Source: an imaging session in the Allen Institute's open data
# Deep visual cortex under a picture that would not change

The mouse in this session would not wait. Its task was to lick when a flashing picture changed, and every early lick postponed the change. It licked early about a thousand times, so a single picture often flashed for minutes on end, once for nearly six. Its impatience turned a test of change detection into an experiment on monotony, and the excitatory neurons deep in its primary visual cortex gave two unexpected answers.

First, the cells that answered a picture never gave up on it. Their average response fell by more than half after the first flash, then lost only about another quarter over the next few hundred. Second, the busiest neurons were ones that the pictures switched off. Thirteen of 89 cells fired in the grey gaps between flashes, and they produced half of all the detected activity. When the pictures finally stopped, their activity tripled while the rest of the population grew quieter.

## The circuit and the experiment

Primary visual cortex receives the eye's signals through the thalamus. Its excitatory neurons respond to particular patterns in small parts of the visual field, and local inhibitory neurons limit how many respond at once. The cells here lay 375 µm below the surface, probably in upper layer 5 near the border with layer 4. Layer 5 is a main output of the cortex, with axons running to other cortical areas and to structures that guide movement.

The cells made the calcium indicator GCaMP6f, which brightens when a neuron fires. A two-photon microscope imaged one plane, about 350 by 400 µm, 31 times a second. Responses are given as percentage changes in fluorescence after removal of the glow of the neuropil, the surrounding mesh of axons and dendrites. "Detected activity" means the summed size of distinct calcium transients, a measure that favours bursts over single spikes.

The mouse, a five-month-old female on a running disc, knew the eight natural pictures from 44 earlier sessions. Each flash lasted 250 ms and was followed by 500 ms of grey. Occasionally a flash was left out. Five minutes of steady grey came before and after the hour-long task, followed by ten showings of a 30-second film. All measurements below come from this one session.

## 1. The mouse followed its own rhythm

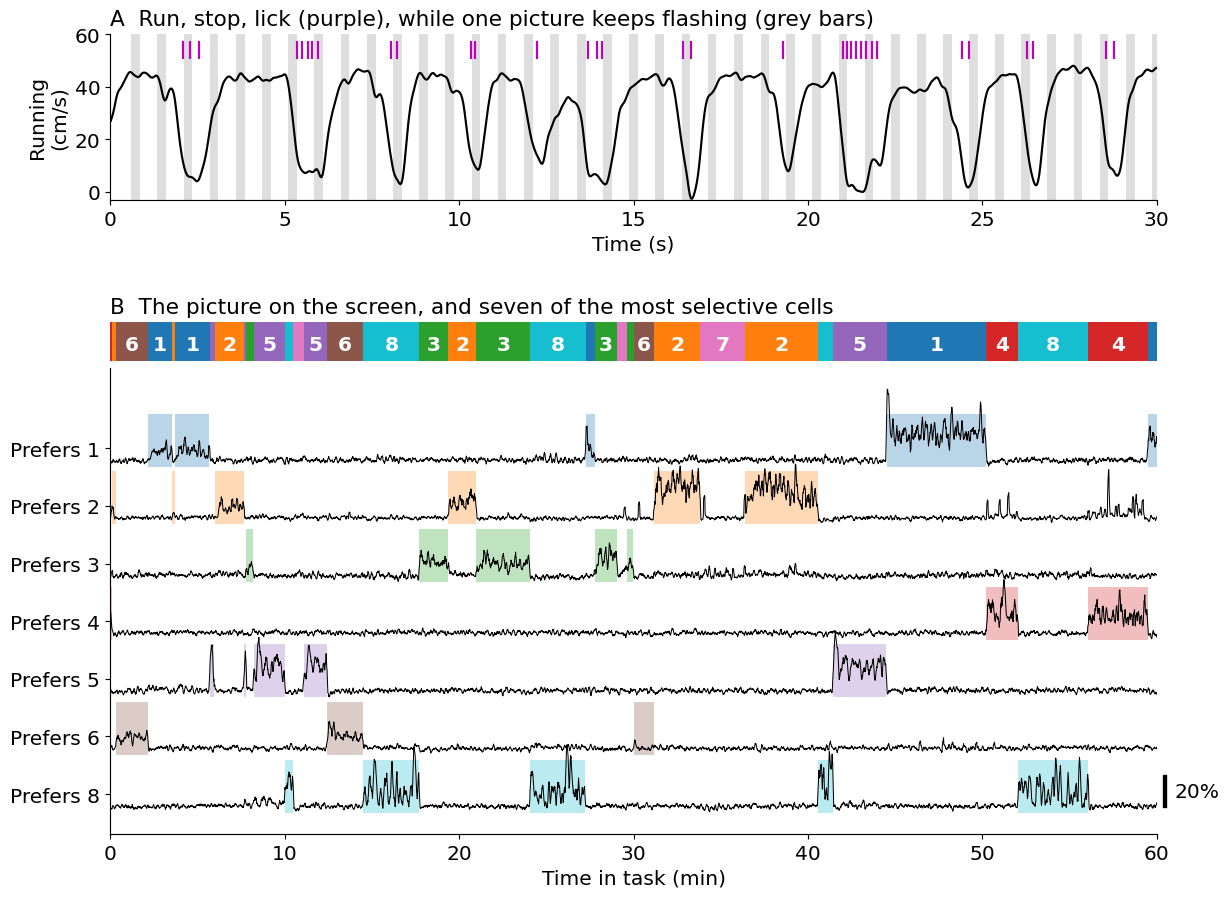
The mouse ran at around 40 cm/s, braked, licked and ran again, with a median of 3.1 seconds between bouts of licking (panel A). It aborted 1,078 of 1,117 trials, and the picture changed only 34 times. A block, meaning an unbroken series of one picture, lasted a median of 129 flashes and at most 457.

The mouse earned water on 29 of the 34 changes, but this 85% success rate flatters it. In 13 of those 29 it was licking within 150 ms, too soon to be a reaction. It licked after all five sham changes, and after about two-thirds of unchanged flashes that came equally long after its last lick. When the pictures ended, the cycle carried on for most of a minute in front of a blank screen. Vision did contribute: a real change made a lick more likely, and bouts began twice as often during a flash as in mid-gap. But the behaviour looks mainly like a habit of timing.

This has a useful side. The mouse made nearly the same movements a thousand times without a change of picture, so the effects of seeing a change can be separated from those of stopping and licking.

## 2. Three groups of cells divide each flash cycle

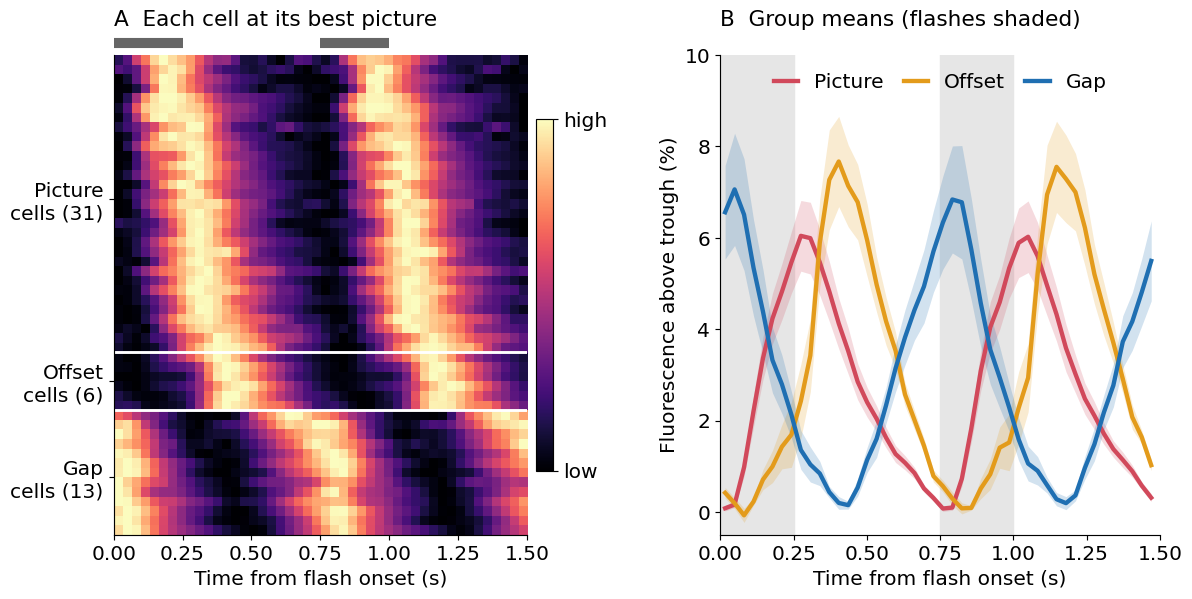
Fifty of the 89 cells (56%) followed the flashes with a reliable swing of at least 2% for at least one picture. None did so when flash times were scrambled. They took turns through the cycle.

Thirty-one picture cells rose while the picture was on, most steeply at about 150 ms, and peaked at about 310 ms. They were choosy. Fifteen reached half of their best response for only one of the eight pictures, and another ten for two.

Six offset cells rose most steeply about 90 ms after the picture vanished. They too were selective, three of them for a single picture. A likely explanation is that, for these cells, the switch from a particular picture back to grey is itself the right local change of light and dark.

Thirteen gap cells climbed through the grey interval and were cut off within about 100 ms of the next flash. Their detected activity was 7.6 times higher at the end of the gap than at its low point around the end of the flash.

Three further cells were ambiguous and 36 had no clear response. The groups are divisions of a fairly continuous sequence, but they were repeatable: of 40 cells that responded in both of two separate sets of blocks, 37 kept their group. The neuropil brightened with the flashes, and without its full removal 82 cells would have seemed responsive. The gap cells' opposite rhythm was present even in uncorrected fluorescence.

## 3. Most adaptation takes a single flash

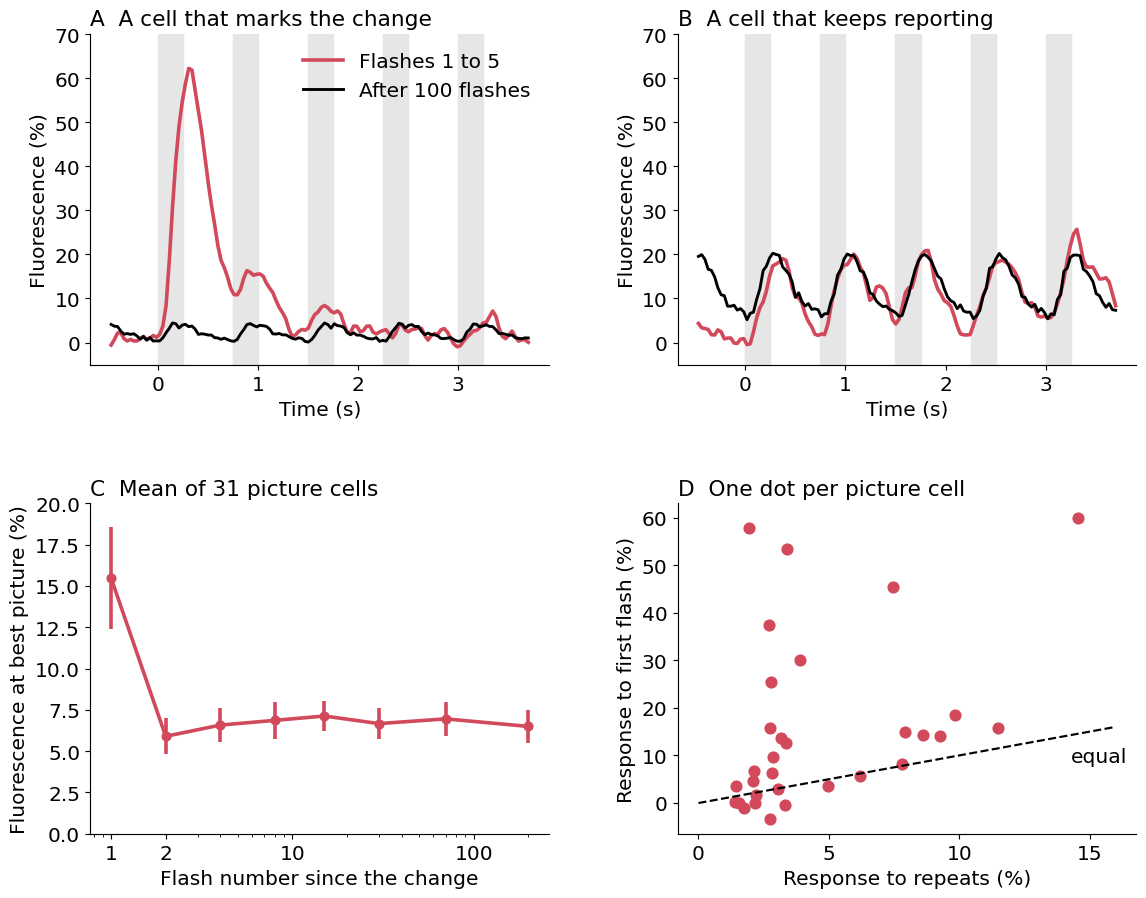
On the first flash of their best picture, picture cells rose on average 15.5% above rest. On the second flash they reached 5.9%, part of it the afterglow of the first. Beyond the hundredth they still reached 6.5% (panel C).

That flat average hides a slow fade. Picture cells responded more during fast running than during stops (4.6% against 3.5% within the same blocks), and the mouse ran less early in a block, just after its reward. With only running flashes compared, cells identified from other blocks kept 77% of their response between flashes 11–40 and flashes beyond 100 (95% confidence interval, 70–86%). The response fell in 12 of 14 long blocks, and the neuropil response faded by a similar 22%.

Most of the repeat response nevertheless survived, as the lower panel of the first figure shows. A cell switches on when its picture arrives, stays on for minutes, and falls quiet when the picture leaves. Response sizes did vary between blocks, and one of those cells barely answered its picture's last appearance.

The population therefore went on carrying the identity of the picture. A single flash's activity identified it 91% of the time in blocks not used to train the readout, against 12.5% by chance. Within long blocks, accuracy was 95% at flashes 11–40 and 94% after the hundredth. Behaviour added little noise. Across all cells, running, pupil size and brain movement together explained a median of 1% of the flash-to-flash variation within a block.

Synapses that weaken with use and recover at a fixed rate settle at a steady strength under regular stimulation. That is a plausible source of the first steep drop and the near-plateau after it, although synapses were not measured here. The fade over minutes points to a second, slower process, perhaps further adaptation or the waning of arousal after a reward.

## 4. A minority of cells marks the change

The average drop after the first flash hides very different cells (panels A, B and D above). Twelve of the 31 picture cells responded more than three times as strongly to the first flash as to repeats. One rose by 53% at the change and by 3% thereafter. Sixteen others responded less than twice as strongly, and they included seven of the nine cells with the largest responses to repeats. Each cell met its best picture as a change only two to six times, so individual ratios are rough. Their ranking nevertheless held across separate changes (rank correlation 0.62).

Stopping and licking do not explain the burst. Averaged over all pictures, preferred or not, picture cells responded by 3.1% to a change and by 0.9% to repeats of the same picture with similar braking and licking. The neuropil gave 4.5% against 1.3%. Three cells supplied 35% of the extra response among all 89. The burst also kept its content, since the readout trained on repeats named the new picture on 30 of 34 changes.

A short rest did not restore the burst. After an omitted flash, which allows 1.25 seconds of grey, picture cells responded by only 1.2%, little more than to an ordinary repeat. Whatever repetition uses up seems to need longer than that to recover. Hu and colleagues (2021) showed that a network with depressing synapses can solve this task and resembles the recorded cortex. Heintz and colleagues (2022) found that the direction of adaptation in individual neurons depends on their balance of inhibitory inputs. Either mechanism could differ between the cells that mark a change and those that keep reporting.

Two results resist a simple reading. On the five changes that the mouse missed, the neuropil burst was intact (4.8%, against 4.5% on rewarded changes), yet the picture cells responded weakly (0.4% against 3.6%). But four of those misses were licks that came just too late, and all five fell in the first 18 minutes. None involved the two pictures whose bursts were nearly five times those of the rest, so a link to perception remains open. Bursts were also larger after longer blocks (rank correlation 0.48), as a signal of surprise might be. But blocks lengthened as the hour went on, and the relation vanished (0.05) once time and picture identity were allowed for.

## 5. The busiest cells are released by grey

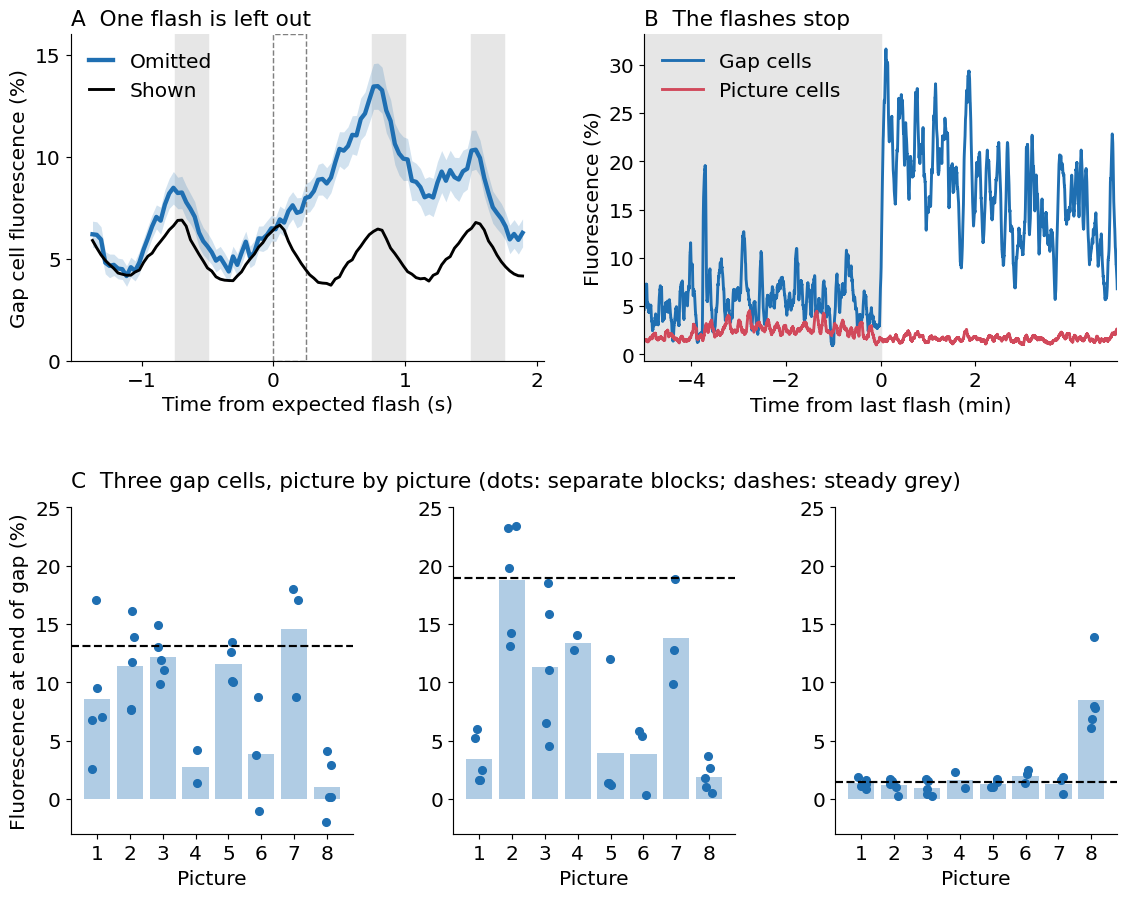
Gap cells made up 15% of the population and produced 52% of the detected activity during the task. The 31 picture cells produced 26%.

A cell that ramps up before each flash might seem to be predicting it. When a flash was left out, the gap cells as a group simply went on climbing, with no step at the moment it was due (panel A). They reached 12.1%, against 5.7% at the end of an ordinary gap. Eight cells in the whole plane rose significantly during omissions, and seven of them were gap cells.

The end of the task was more telling (panel B). Within about three seconds of the last flash, the gap cells rose to a high level. They averaged 21.8% in the first minute of grey, against 5.3% in the last minute of pictures. The mouse, still in its habit, moved about as much in one minute as in the other, averaging about 25 cm/s and 1.6 licks a second. In the fifth minute of grey the cells were still at 13.8%.

Twelve of the 13 gap cells were more active in that grey period than in the preceding five minutes. They now supplied 81% of the detected activity, and the total for the plane rose 1.7-fold, with two cells providing two-thirds of the rise. The 76 cells outside the group together fell by 40%, and the neuropil did not change. When the task began, gap cells had fallen from 6.4% to 1.9%, while other cells took over and kept the total about level. The film pushed the gap cells down again, to 4.3%, and they rose once more when it ended.

Most of these cells therefore need no rhythm and no expectation of a picture in order to fire. The simplest account is that they have a steady drive, that each picture recruits inhibition which interrupts it, and that the ramp is their recovery. A withdrawal of excitation would look the same in a calcium recording.

Their drive probably depends on the animal's state. Gap cells were more active during running than during stops (6.6% against 4.4%), though the brain also shifted with running. They were also nearly three times as active in the grey after the task as in the grey before it. The pupil widened by about a quarter over that hour and the imaged field drifted by about 10 µm. Arousal, a shift of focus and an after-effect of the pictures are all possible causes of this slow rise. The slow changes cannot explain a jump within seconds.

Depth probably matters. In the upper layers, Garrett and colleagues (2020) found such ramps to be common in VIP inhibitory neurons and rare in excitatory ones. In electrical recordings from this task, Nitzan and Buzsáki (2025) found that stimulus-suppressed neurons become more common in deeper layers, fire more at rest and ramp straight through omissions. Most gap cells fit that description well.

## 6. Activity in the gap depends on the picture

In one respect the gap cells seem to depart from that report, which found no significant difference between pictures in its suppressed neurons. Here, 9 of the 13 gap cells depended on which picture was flashing (panel C). A cell could stay active throughout a block of one picture, fall nearly silent for minutes under another, and repeat the pattern when those pictures returned.

Picture identity explained a median of half the variation between blocks, against 23% with shuffled labels. Nine cells still passed after allowance for drift, running and pupil size, and gaze did not differ reliably between pictures. Around the end of the gap, 350 ms or more after the picture had gone, these 13 cells alone identified it 35% of the time, nearly three times chance.

The cells did not share one ranking. Seven different pictures were the best for at least one of them, and their preferences were uncorrelated on average. This argues against one blanket of inhibition that is merely heavier for some pictures.

Two mechanisms may be mixed. In eight cells, even the best picture left average activity below its level on the steady grey after the task, as though pictures differed only in how much they suppressed. Only one stayed below the quieter grey before the task, however, so some excitation by pictures cannot be ruled out. Two other cells reached three and five times their grey level after one particular picture. One of these, on the right of panel C, was nearly silent otherwise and fell during omissions. It looks like a delayed response or rebound to a specific picture.

A guess at why this selectivity showed up here is that long blocks let small differences in suppression accumulate, and that calcium signals exaggerate differences in bursting. It need not be a memory that the animal uses.

## 7. A film wakes the silent cells, and neighbours stay independent

Most of the 36 cells that ignored the repeated pictures were still visual cells. Twenty-six of them responded reliably at particular moments of the film, with a median peak of 17% on showings not used to find that moment. Their best swing to a repeated picture had been about 1%. The proportion is probably inflated, because a cell silent in both task and film might never have been found. In all, 70 of the 89 cells had a reliable film peak, including 12 gap cells, most of which can therefore be excited by the right scene despite being suppressed on average.

The film offers motion, many more patterns and far less repetition, and this session cannot say which mattered most. Silence during the task probably reflects narrow tuning meeting a small, familiar set of pictures.

None of these roles formed a visible map. Beyond 20 µm, where cell outlines no longer overlap, distance did not predict similarity in picture preference (rank correlation 0.02) or film response (0.01). Gap cells lay an average of 170 µm apart, against 174 µm for random sets of cells. This fits the known fine intermingling of preferences in mouse visual cortex, and suggests that a cell's role comes from its particular connections.

## What this patch of cortex reports

A target listening to these neurons could read three messages. A few cells say, flash after flash, which picture is present. A partly overlapping few add a single burst when it has just changed. A small, very active group fires most when the screen is empty, at a level coloured by what was last there.

The first two messages were available in a mouse that made little use of them, so they do not seem to require good performance on the day, although weeks of training may have shaped them. Whether the three travel to different targets is unknown. The proportions come from one plane in one animal, and they count only neurons active enough to be found.

